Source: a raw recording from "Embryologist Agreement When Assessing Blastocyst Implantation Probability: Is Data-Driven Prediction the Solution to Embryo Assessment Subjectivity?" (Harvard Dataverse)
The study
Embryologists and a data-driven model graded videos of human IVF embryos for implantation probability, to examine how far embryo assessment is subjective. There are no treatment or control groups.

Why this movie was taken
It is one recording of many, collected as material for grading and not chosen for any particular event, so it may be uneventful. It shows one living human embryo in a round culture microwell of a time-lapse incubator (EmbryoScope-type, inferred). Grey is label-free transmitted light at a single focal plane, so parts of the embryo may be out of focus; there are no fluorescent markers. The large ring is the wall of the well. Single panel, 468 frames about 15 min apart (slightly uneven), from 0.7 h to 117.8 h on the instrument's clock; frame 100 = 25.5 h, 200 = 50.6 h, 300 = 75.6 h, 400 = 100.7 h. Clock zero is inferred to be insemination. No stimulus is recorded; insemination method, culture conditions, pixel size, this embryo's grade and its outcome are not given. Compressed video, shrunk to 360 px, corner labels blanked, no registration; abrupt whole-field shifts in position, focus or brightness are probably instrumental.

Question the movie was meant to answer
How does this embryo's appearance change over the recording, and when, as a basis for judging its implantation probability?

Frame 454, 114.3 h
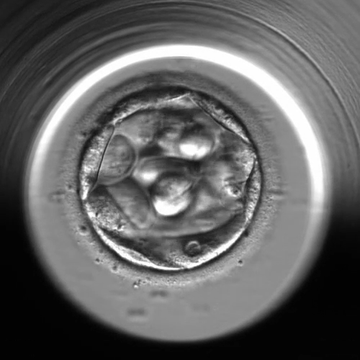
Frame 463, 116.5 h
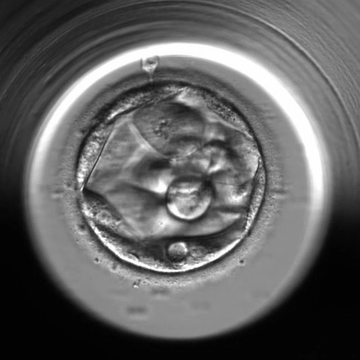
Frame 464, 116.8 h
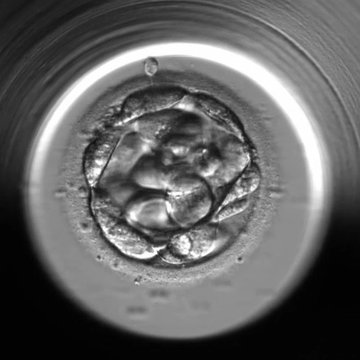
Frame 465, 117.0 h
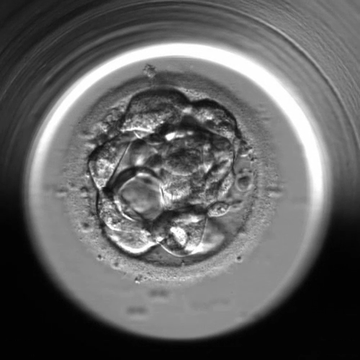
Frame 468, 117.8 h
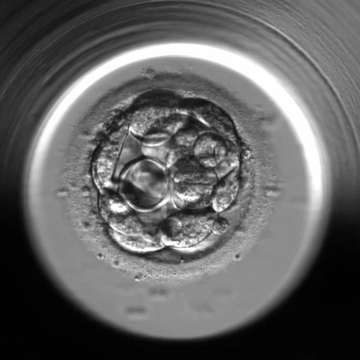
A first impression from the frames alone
An external bleb inflates and shrivels along with blastocoel pressure. Seen: a bleb on a thin stalk appears outside the zona by about 114.5 h and swells until about 115.5 h, while expansion of the main contour levels off from about 115.3 h. It is a small granular remnant at 117.0 h, one frame after collapse starts, and does not refill by 117.8 h. Inference: a narrow channel may connect it hydraulically to the embryo, making it a pressure gauge or even a relief valve. The lag of about one frame could reflect flow resistance in the stalk. It could also have ruptured independently.

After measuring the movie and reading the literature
Tiny stalked bleb outside the embryo's shell
In one filmed human embryo a tiny stalked bubble grew outside the shell as the embryo swelled and shrivelled about the time the embryo collapsed, but in between it shrank while the embryo was still growing, so it is not shown to be a pressure gauge or a relief valve.

The test the pressure idea needs came out against it: bleb size should follow embryo size, and in this single event (1 of 1) it did not. The deciding tests, a membrane label, a fluid dye and imaging each minute, cannot be run on these data.

What is seen is real. Late on day 5 the embryo fills its zona and still swells. A speck appears outside the zona at about 114.5 h (frame 455), and by 458 it is a refractile bleb about 20 px across on a stalk about 3 px wide that crosses the zona in projection. It is still standing at 464, the first collapse frame, and is a granular remnant from 465 to the end. Mean width in the clean outer band is 0 px in 450-454, 18.8 at 458, 12.5 at 463 and 464, 10.1 at 465 and 7.9 at 468. Drift is at most 0.2 px, and sharpness triples only in the bleb window. Averaging or compression would not make this. A single focal plane could hide changes of shape along the line of sight, and the well ring clips the top of the bleb.

Now the interpretation. For it: the bleb grows during expansion and is lost within one or two frames of collapse onset. Against it: from 458 to 460 the bleb narrows by a third while the embryo does not shrink (191.3 to 191.8 px), and from 463 to 464 its width is unchanged while the embryo loses about 31% of its volume (hand contours, sphere assumed). A delay could explain the second, not the first. As a relief valve it fails: even as a 22 px sphere it is 0.16% of the blastocyst, the loss by 464 is about 197 bleb volumes, and the visible gap opens mainly at lower right.

The better reading, untested, is a bit of cell or cytoplasm squeezed through a narrow breach and lost when the cells pulled away. Mouse embryos give the nearest precedent: swelling drove cytoplasm out through a sperm-made breach or a drilled hole of about 5 um, not a 1 um one (PMC5911372). What remains new is one human example whose loss roughly coincides with collapse. Independent death of the bleb fits nearly as well, since it was already shrinking. A dark smudge on the zona at the same angle from at least frame 198 may be an old defect or mere debris.

None of 3 other movies shows such a bleb, but only 1 (JGCP_396) expands and collapses in clear view. Failure to refill is uninformative, as the embryo had not re-expanded. The record is silent on ICSI and hatching, and the paper was not available.

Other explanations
Exclusive of the best explanation; the five sum to 1.
1. Hydraulic coupling to the blastocoel (pressure gauge): about 0.10. For: growth during expansion, loss within one or two frames of collapse. Against: two of the three phases contradict it. The bleb narrowed from 18.8 to 12.6 px (458-460) while the embryo did not shrink (191.3 to 191.8 px), and its width did not change from 463 to 464 (12.5 and 12.5) while the embryo lost about 31%. A lag could rescue the second but not the first. Shape change along the line of sight is not excluded.
2. Independent rupture or death of the bleb, coinciding with collapse: about 0.20. For: n = 1, and the bleb was already shrinking from 458. Against: close timing.
3. External debris or cumulus remnant: about 0.08. For: dark smudge at the same angle from at least frame 198. Against: growth to about 20 px in under 1 h, and a stalk.
4. Focus, codec or projection artefact: about 0.02.

Relief valve, judged separately as a function: rejected. A generous 22 px sphere is 0.16% of the blastocyst volume, and the loss by 464, with the bleb still standing, is about 197 bleb volumes. Flow through the bleb out into the medium is not directly imaged, but the bleb is still turgid and the visible gap opens mainly at lower right, on the other side.

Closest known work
NEAREST, opened: PMC5911372 (passages), mouse. Same: swelling in pure water drove cytoplasm out through the sperm-made zona breach of fertilized embryos, not through an intact zona or a ~1 um hole, and did through a ~5 um hole; in drilled embryos a small mass emerged, stopped, and the embryo hatched elsewhere. Different: mouse, osmotic shock or drilled holes, no protrusion followed through a collapse in the passages read. What is left as new: one human example of a stalked bleb that shrivels at about the time of spontaneous collapse.

PMC8967278 (opened), human: fluid injected under the zona extrudes trophectoderm through an opening; made by the operator.
PMC10546075 (opened), human review: spontaneous collapse 37.0% pooled, mechanism unclear; no external bleb in the passages read.
PMC5383253 (not opened, abstract), mouse '8'-shaped hatching. PMC6993169 (not opened, abstract), human collapse.
Lead only, not opened: Gonzales et al. 1996, cited in PMC10546075.

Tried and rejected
Polar segmentation and area measure were contaminated by a dark zona patch; replaced by width in the clean outer band at three thresholds. Automatic contour fails at 465-466; replaced by hand contours for 463, 464, 468, whose 463 value (188.4) is 2% below the automatic one (193.1). The +/-3 px vertex jitter changes area by under 2% but does not cover error in judging the contour or the sphere assumption. The proposed lag test (bleb volume against cavity volume) cannot be done properly: one event, 15-min steps, clipped bleb. No channel found before 455. No decisive sign of ICSI. Ten literature searches found no human report of a stalked bleb deflating with collapse; the open collection is incomplete.

